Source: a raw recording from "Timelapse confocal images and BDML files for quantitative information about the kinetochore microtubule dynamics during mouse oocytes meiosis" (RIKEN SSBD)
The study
The authors film live mouse oocytes in meiosis I to ask how Aurora B/C kinase and the phosphatase PP2A-B56 regulate attachment of kinetochores to microtubules.

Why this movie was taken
It is one of a series made to follow kinetochores and chromosomes in an experiment with the Aurora B/C inhibitor AZD1152. The archive labels every oocyte of the series as treated, but untreated controls may be included, so this oocyte's treatment is unconfirmed; dose and time of addition are unknown. Green is mEGFP-CENP-C (kinetochores); red is H2B-mCherry (chromosomes). Microtubules are not labelled, so attachments cannot be seen directly. Single panel: maximum projection of 17 planes 1 µm apart, a 30 µm field around the chromosomes, not the whole oocyte; 0.059 µm per pixel. There are 151 consecutive time points in 5 joined segments; interval and real times are unknown. File order was reversed so that the movie should play forwards (inferred). The field seems to be re-centred during imaging, so sudden whole-field shifts are probably not chromosome movement, and chromosomes can leave the imaged volume. Contrast is fixed, without registration or bleaching correction; faint speckle is noise. Depth is lost in projection.

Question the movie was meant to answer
How do the positions and arrangement of kinetochores and chromosomes change over time in this oocyte during meiosis I?

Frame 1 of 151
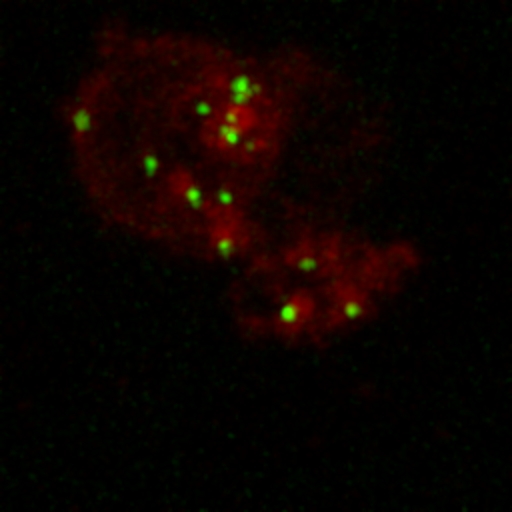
A mouse oocyte entering meiosis I carries 20 bivalents, each a pair of homologous chromosomes held together by crossovers and arm cohesion. Each homologue's two sister kinetochores normally act as a unit, so a bivalent has to attach its two homologues to opposite spindle poles. The acentrosomal spindle forms slowly and early attachments are often wrong. From other work, Aurora B/C destabilises faulty attachments by phosphorylating kinetochore proteins, while PP2A-B56 opposes this and lets attachments stabilise. Inhibiting Aurora B/C should disturb that balance, but whether this oocyte was treated is unconfirmed, and attachments can only be guessed from how CENP-C-marked kinetochores move and align.

The oocyte now seems to be at the germinal vesicle stage or close to its breakdown, with chromatin only partly condensed. H2B is spread as faint, patchy chromatin, with no compact bivalents, and part of it curves around a dark, rounded space about 12 µm wide. That is probably the nucleolus, which full-grown oocytes typically surround with chromatin. CENP-C resolves roughly 15 foci, some clustered and several beside denser H2B patches. That is far fewer than the 40 expected homologue kinetochores, so centromeres are probably still grouped in chromocentres, though overlap and unimaged depth also lower the count. The kinetochores show no plate or paired alignment, so there is no sign yet of spindle-driven organisation.

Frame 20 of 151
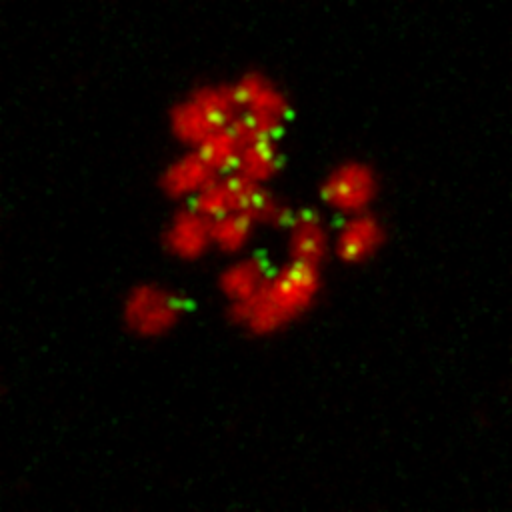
The oocyte has passed from the germinal vesicle stage into early prometaphase I: the chromatin has condensed into bivalents and spindle assembly has probably begun. Faint H2B chromatin first drew into threads and loops while the rounded space shrank to about 10 µm; then, between frames 6 and 7, its chromatin rim collapsed abruptly into a dense mass. In other mouse oocytes with a chromatin-ringed nucleolus, chromatin condenses just as abruptly at the nucleolar site when the envelope breaks down (PMC4016838), so breakdown was probably at or near this moment. The whole complement then gathered from about 22 to 13 µm across and shortened into thick bodies about 3 µm across. CENP-C now resolves roughly 30 foci, so clustered centromeres have probably separated as bivalents individualised.

Many kinetochores now face the interior of the group while chromosome arms point outward. A few bivalents have moved apart, and the outlying one keeps two foci on its inward side. In other mouse oocytes, this arrangement arises when chromosomes ring a central microtubule mass that pushes arms outward, so the same probably applies here. No plate has formed, but it would not be expected this early, so nothing yet indicates Aurora B/C inhibition.

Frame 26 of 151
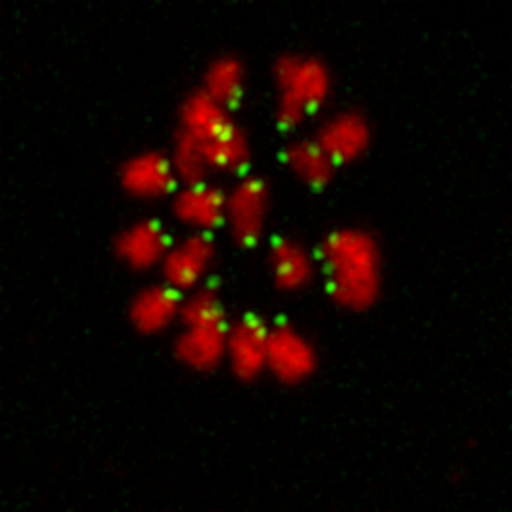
The bivalents are spreading over what is probably an expanding ball of spindle microtubules, a normal step of prometaphase I. The crowded cluster steadily opened into a rough ring, lengthening from about 15 to 19 µm, and the formerly isolated bivalent now sits in its rim. Most arms point outward, with both homologues' kinetochores side by side on the inner edge, which strengthens the earlier reading. In other mouse oocytes, kinetochores at this stage mainly touch the sides of microtubules while arms are pushed out, forming a "prometaphase belt"; the same probably applies here.

CENP-C now resolves nearly 40 foci, close to the expected one per homologue, as the bivalents separated. One bivalent inside the ring is elongated, with kinetochores at opposite ends about 3 µm apart. It could be under early bipolar pull, but its angle to the view or lateral contacts could look the same. Its neighbours share no common axis, so spindle bipolarity is not yet evident, and nothing points to Aurora B/C inhibition.

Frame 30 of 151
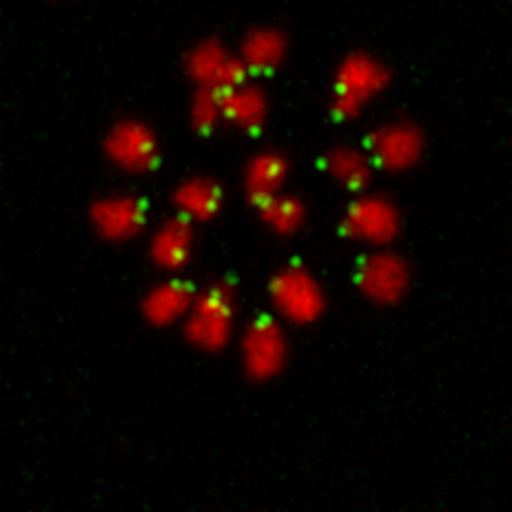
The spindle, which is not labelled, is probably still growing and pushing chromosomes outward, so the bivalents are spreading further into a prometaphase belt. The ring widens steadily from about 15.5 to 19.5 µm but lengthens only slightly, to about 21 µm, so it becomes rounder. A joined chromatin mass on its rim resolves into two bivalents, each with two kinetochores facing inward. In other mouse oocytes, arms are ejected while kinetochores ride on the sides of microtubules, which fits this arrangement. A turning or flattening chromosome group could also broaden its projection.

The elongated inner bivalent did not stay extended: its kinetochores went from about 3 to under 2 µm apart. That weakens the earlier idea of bipolar pull; it probably tilted or had only transient contacts. It and a neighbour now nearly touch at their kinetochores, perhaps only in projection. Without a shared axis or plate, stable biorientation is not evident, and Aurora B/C activity cannot be judged.

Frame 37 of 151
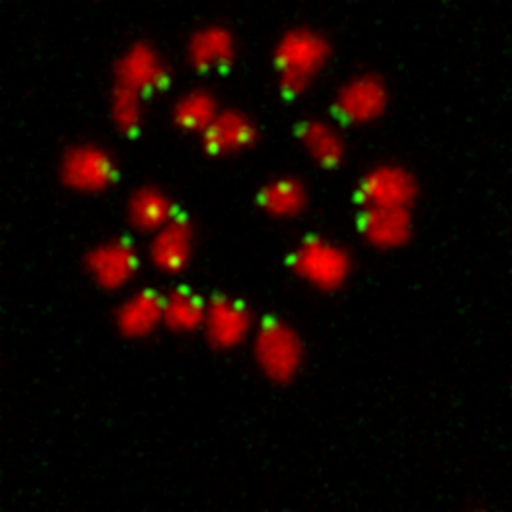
Outward spreading has nearly stopped, but the bivalents keep sliding and spacing out over what is probably the surface of the spindle ball, still in prometaphase I. The group widens only from about 19.5 to 21 µm, levels off, and stays about 21 µm long. A crowded cluster on the rim opens, and another joined mass resolves into two bivalents with inward-facing kinetochores, so roughly 20 bodies can now be counted. Two other rim bivalents drift into contact. This mixed motion fits lateral gliding along microtubules better than uniform expansion, though tilt of the group could contribute.

The two inner bivalents whose kinetochores nearly touched separate, so that contact was brief or only a projection. Another inner bivalent keeps its kinetochores at opposite ends, about 2 to 2.7 µm apart. It could be under early bipolar pull, but it does not prove biorientation: neighbours still point differently and no plate forms. Aurora B/C activity cannot be inferred.

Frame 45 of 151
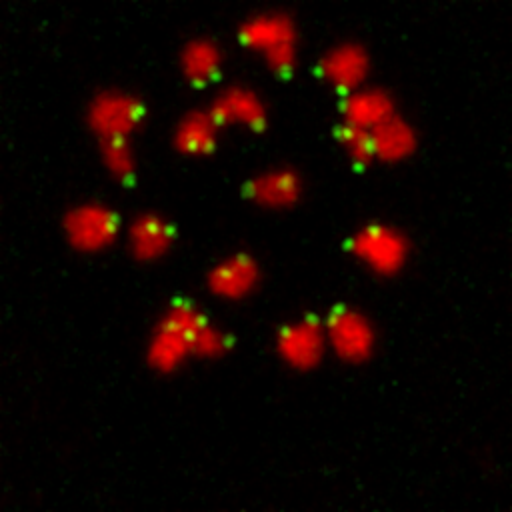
The oocyte remains in prometaphase I: its bivalents rearrange around what is probably a spindle ball that has stopped expanding, as the group stays about 21 µm across. Most rim bivalents turn in the same direction about the group's centre, by roughly 10 to 30°. The spindle and chromosomes probably rotated together, though the whole oocyte could have rolled.

Some motion is more local. Three rim bivalents crowd together, while two inner neighbours that had touched separate by about 5 µm, consistent with gliding along microtubules. The inner bivalent suspected of early bipolar pull shifts into the rim, and its kinetochores close from about 2.5 to near 1.2 µm before overlap hides them. Its extension was not stable, or it tilted. Others now look stretched, including an arched bivalent with kinetochores at its two ends, about 2.3 µm apart, but their axes differ. With no plate, stable biorientation is still not evident, and this early disorder does not reveal Aurora B/C inhibition.

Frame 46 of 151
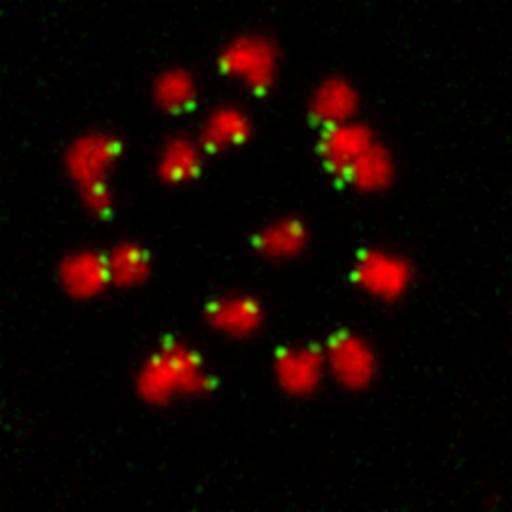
The oocyte is still in prometaphase I, and its bivalents keep adjusting individually within an arrangement that stays about 21 µm across. Nearly all moved roughly 2 µm the same way in this single interval, most likely drift or re-centring. Relative to that, many rim bivalents turn together by only about 5°, too little to say whether the spindle or the whole oocyte rotated.

Local movements are more informative. The central bivalent moves about 2 µm away from the arched one, while two neighbours on the rim come into contact, fitting continued gliding along microtubules. One inner bivalent's kinetochores separate from about 1.3 to 2.2 µm, whereas the arched bivalent's draw in from about 2.3 to 1.8 µm. Changing pulls or tilting could cause either change. The central bivalent holds its kinetochores at opposite ends, about 2.2 to 2.4 µm apart, so it may be under bipolar tension, but one interval cannot establish stable biorientation. With no plate, Aurora B/C activity remains unreadable.

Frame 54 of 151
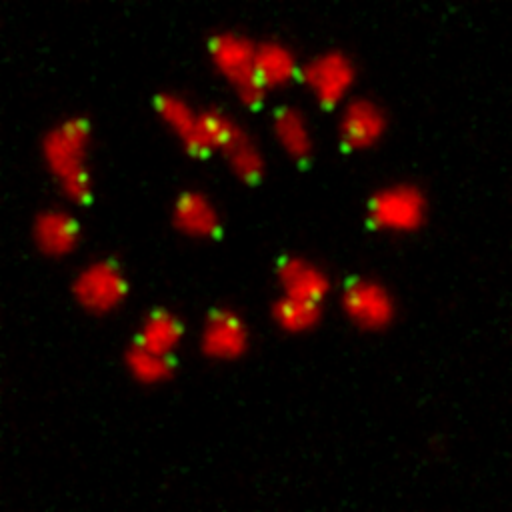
The first hint of spindle bipolarity appears in prometaphase I: several bivalents are stretching along a similar axis, probably because their homologues are now pulled towards opposite sides. The clearest began compact, with kinetochores about 0.9 µm apart; these separated progressively to roughly 3.5 µm as its H2B-marked body became a slender rod. The earlier central bivalent moved about 6 µm to join this group, swung round, then late in the interval lengthened from about 2 to over 3 µm. Another, emerging from a crowded rim cluster as it dispersed, reached about 3.4 µm. Tilting towards the image plane could exaggerate these changes, but hardly explains several axes agreeing within about 20°.

The transition is uneven. Many bivalents on the opposite rim still face inward with side-by-side kinetochores, suggesting lateral contacts or incomplete biorientation. No plate exists, and the alignment is recent, so stable attachment is unproven and Aurora B/C activity remains unreadable.

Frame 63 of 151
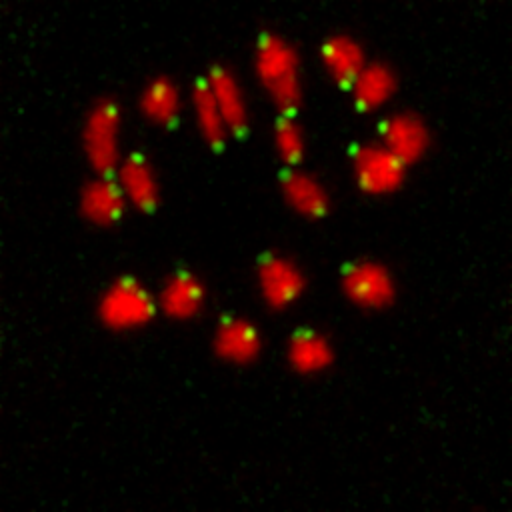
Bipolar organisation is strengthening in prometaphase I: bivalents on one side of the group now form a loose, curved row, most stretched along nearly the same axis. This supports the earlier hint that their homologues are being pulled towards opposite spindle poles. An arched mass on the rim resolves into two elongated bivalents, with kinetochores about 3.7 and 2.9 µm apart. Overlapping inner bivalents slide apart, and two settle side by side as parallel rods spanning about 3.9 µm each. The lone central bivalent travels about 6 µm into this row, and the shared axis turns by roughly 20°, perhaps with the spindle.

Tension is probably still uneven or changing. One small inner bivalent shortens from about 3.3 to 2.2 µm between kinetochores, unless it tilted. Bivalents across the central gap stay compact, many with kinetochores facing inward, suggesting lateral or incomplete attachment. The group remains about 20 µm long along the shared axis, so congression to a plate has not occurred, and Aurora B/C activity is still unreadable.

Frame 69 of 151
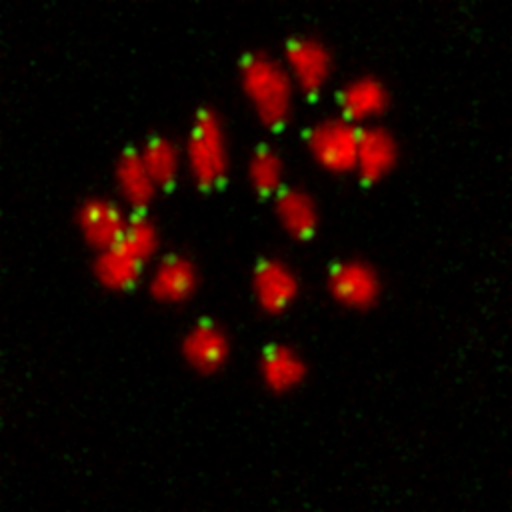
The spindle is extending bipolar pull to more bivalents, but unevenly, as prometaphase I continues without a plate. One outer bivalent at the edge of the stretched row lengthens progressively, its CENP-C-marked kinetochores parting from about 2.2 to 3.3 µm near the shared axis. The two parallel rods slide over each other yet keep long spans, which favours sustained opposing pull.

Other bivalents are still moving or losing extension. A formerly elongated one arches, turns, and shortens from about 3.7 to 2.4 µm before crowding obscures its kinetochore pairing, so its attachments may have changed, though it could have tilted. It joins a cluster at one side, where a dense H2B mass has resolved into two bivalents. An inner bivalent drifts toward the opposite group, then returns about 2 µm in one interval, probably under shifting forces from the two poles.

Far-side bivalents remain compact, one with its kinetochores still side by side. Congression is incomplete, and Aurora B/C activity remains unreadable.

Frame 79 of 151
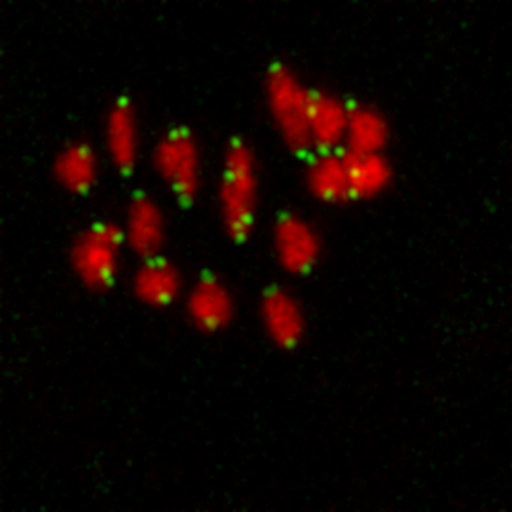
The spindle's bipolar pull now reaches the far-side bivalents, and the group begins to congress in prometaphase I. The clearest case started with its CENP-C-marked kinetochores nearly side by side; about midway through they parted, reaching roughly 3.3 µm along the shared axis. This probably marks a switch from lateral or incomplete attachment to biorientation. Its neighbours lengthen too, one from about 2.4 to 3.4 µm. A bivalent leaving the side cluster emerges with kinetochores at opposite ends, about 3.3 µm apart, while a rod already at the edge of the row extends slightly, from about 3.7 to 4.1 µm.

The chromosome group shortens along this axis from about 20 to 16 µm over the first two thirds, then levels off. Tilt alone would shorten bivalents and group together, so the opposite changes favour real force.

Congression is incomplete: inner bivalents overlap end to end, stretched ones lie in separate tiers, and another far-side bivalent joins a crowded cluster where kinetochore pairing is unclear. Without a plate, attachment stability and Aurora B/C activity remain unreadable.

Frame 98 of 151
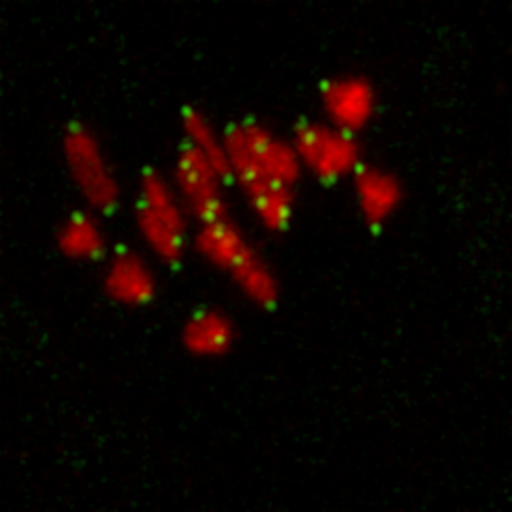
Bipolar pulling now reaches nearly all the bivalents, but they align without yet congressing to a plate, so the oocyte remains in late prometaphase I. An outermost bivalent first curves, with both kinetochores facing inward, then straightens into a slender rod. Its CENP-C foci go from about 2 to over 5 µm apart by mid-interval and stay there. That favours a lasting switch to biorientation over brief tugging. The crowded side cluster also loosens, and two bivalents leaving it have kinetochores at opposite ends, about 3.2 and 3.7 µm apart along the shared axis.

The shared axis then turns by about 20°, mostly in the second half, and the whole group turns with it, so the spindle probably rotated, or the oocyte rolled.

One outlying bivalent moves inward, but another stays compact at the group's edge. The group briefly shortens along the axis to about 14 µm, then lengthens to about 17 and ends near 15.5 µm, so congression makes almost no net progress. Bipolar attachment seems to be outpacing congression, although a tilted plate would also look thick in projection. Aurora B/C activity is still unreadable.

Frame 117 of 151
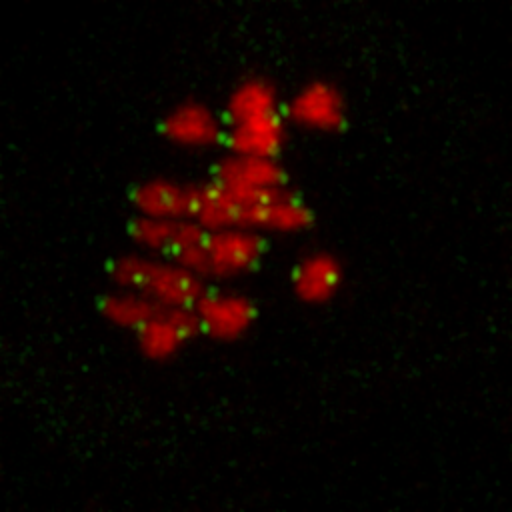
The spindle's bipolar pull holds while the whole chromosome group swings round, but the bivalents still form no plate, so this remains late prometaphase I. Their shared axis turns steadily by roughly 50°, more than twice the earlier turn, and outer bivalents circle with it. The spindle probably rotated with its attached chromosomes, although rolling of the oocyte would look the same. Most bivalents keep CENP-C foci at opposite ends, and the longest rod still spans about 5 µm, which favours sustained opposing tension.

Congression advances only slightly, with the group shortening along the axis from about 15 to 13 µm. One outer bivalent joins the main rows, leaving its former neighbour isolated with kinetochores about 2 µm apart. At one edge, four bivalents spread into three tiers along the axis, and a gap to the main group closes late.

Bipolar pull without plate formation would fit faulty balancing of attachments, including after Aurora B/C inhibition, but slow congression or tilt could also explain it.

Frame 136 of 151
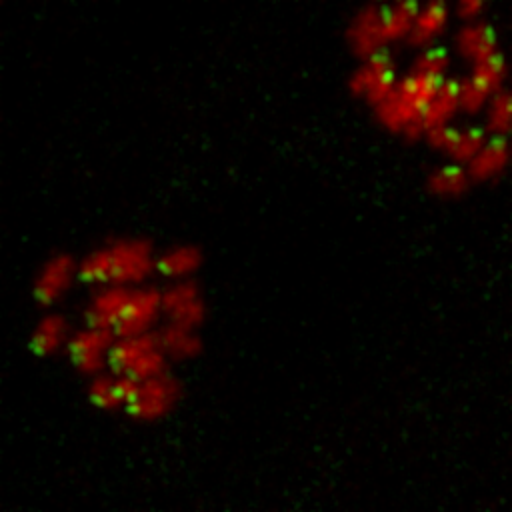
The oocyte enters anaphase I: homologues part abruptly and move to opposite poles, in the direction the movie was presumed to play. In other mouse oocytes, APC/C activates separase, which cleaves arm cohesin, while shugoshin–PP2A-B56 protects centromeric cohesin and keeps sisters together. That fits here, since CENP-C leads each chromosome poleward with arms trailing, and several foci look like close sister doublets.

First the shared axis turns by roughly 60°, then steadies with bivalents still joined. Only in the last few frames do bivalents split, almost synchronously: the two sets lie about 8 µm apart at frame 133 and about 23 µm at frame 136. That distance probably includes spindle elongation. No chromatin visibly lags between them, so bipolar attachment was probably widespread. The set that stays whole resolves about 20 CENP-C foci, and H2B is shared roughly equally as the sets part. That fits balanced segregation, although the other set is cut off and individual homologues cannot be assigned.

No tight plate preceded this: the group was still about 12 µm deep along the axis, with bivalents at its edges. The spindle checkpoint evidently did not block anaphase despite this. Mouse oocytes tolerate a few misaligned bivalents, and Aurora inhibition can also override their checkpoint (PMC3898714), so treatment remains unproven.

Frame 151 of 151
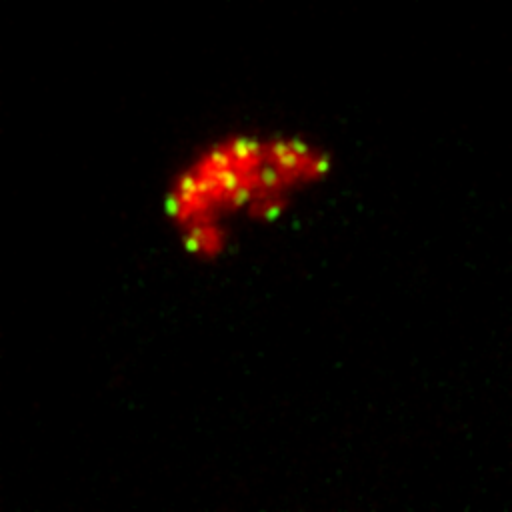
The oocyte completes its chromosome separation and probably moves from late anaphase into telophase I. The two homologue sets move a little further apart, from about 23 to 27 µm, with no chromatin visible between them. In the set about to leave view, CENP-C lines the poleward edge with arms trailing, supporting kinetochore-led transport. The field then re-centres on the other set, so its partner's disappearance is not biological.

Fully visible at last, the remaining set shows roughly 20 CENP-C foci, near the 20 expected for one complete set, although overlap and sister doublets prevent an exact count. It then gradually changes from an open ring about 10 µm across to a crescent about 5 µm deep with brighter, merged H2B. Chromosomes probably cluster as the spindle reorganises, but a ring turning edge-on would look similar.

Broadly successful separation argues against massive attachment failure, but misassigned homologues, polar body extrusion and Aurora B/C inhibition remain unresolved.

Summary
In meiosis I, an acentrosomal spindle must turn random kinetochore contacts into opposing pulls on each bivalent's homologues; separase then releases the arms. Times are frame numbers, because the interval is unknown.

At frame 1 the oocyte holds patchy chromatin with about 15 CENP-C foci, probably clustered centromeres. The chromatin rim around the probable nucleolus collapses abruptly between frames 6 and 7. By frame 20 bivalents have condensed, and by frames 26–37 they spread into a prometaphase belt about 21 µm across, kinetochores inward and arms outward, probably over a growing microtubule ball. Bivalents then glide and turn without a common axis. Around frame 54 those on one side stretch along a shared axis, and by frame 79 far-side bivalents follow, suggesting progressive biorientation. The group shortens along this axis from about 20 µm (frames 63–69) to 16 µm (frame 76), varies between 14 and 18 µm until frame 98, and reaches about 12–13 µm (frames 117–131) without a tight plate, while the axis turns. At frames 132–134 homologues separate almost synchronously. By frame 151 the set still in view forms a compact crescent.

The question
The movie answers this partly. Kinetochores and chromosomes go from clustered foci in diffuse chromatin (frame 1) to an inward-facing ring (frame 37). They become axially stretched bivalents, first on one side (frame 54), then nearly everywhere (frame 98), and finally two separated sets (frame 136). The sequence is clear, but speed is not, because real times are missing. Projection also leaves tilt, plate thickness and some kinetochore pairing uncertain. The movie cannot show how Aurora B/C or PP2A-B56 regulates attachment, because treatment is unconfirmed and microtubules are unlabelled. Comparison helps, though. Another oocyte of the series (120716_L4) also separates into two clean sets, from a group about as deep. Two others (120716_L10, 120713_L12) stretch their chromosomes into one tangled mass and keep no separate sets, which recalls the misaligned chromosomes and failed division reported with high AZD1152 doses (PMC3937256). This oocyte is therefore more probably a control, or weakly inhibited, but the records do not say.

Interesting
1. Anaphase begins without a tight plate, the group still being about 12 µm deep; oocyte L4 does much the same (about 11–12 µm), so this is not peculiar to one oocyte. The checkpoint may respond to attachment more than position; it is known to tolerate a few misaligned bivalents (PMC3898714). Confidence is moderate, since a tilted plate looks thick. Measure 3D positions with a Mad2 or securin reporter, with and without AZD1152.

2. Bivalents stretch unequally: at frame 98 one rod spans about 5 µm between kinetochores while others span about 2 µm. Crossover position, chromosome size, attachment strength or place on the equator (in mouse oocytes, inner bivalents stretch earlier; PMC12457643) could set this extension. The difference is fairly sure, the cause speculative. Measure 3D lengths, identify chromosomes, map crossovers by MLH1 staining in fixed oocytes, and test cold-stable microtubules.

3. The shared axis turns by about 20° (frames 79–98), 50° (98–117) and 60° more before anaphase. The spindle may be rotating, perhaps through actin, or the oocyte may be rolling. The turn is well supported, its source is not. Label tubulin and cortical landmarks in immobilised oocytes, then perturb actin.

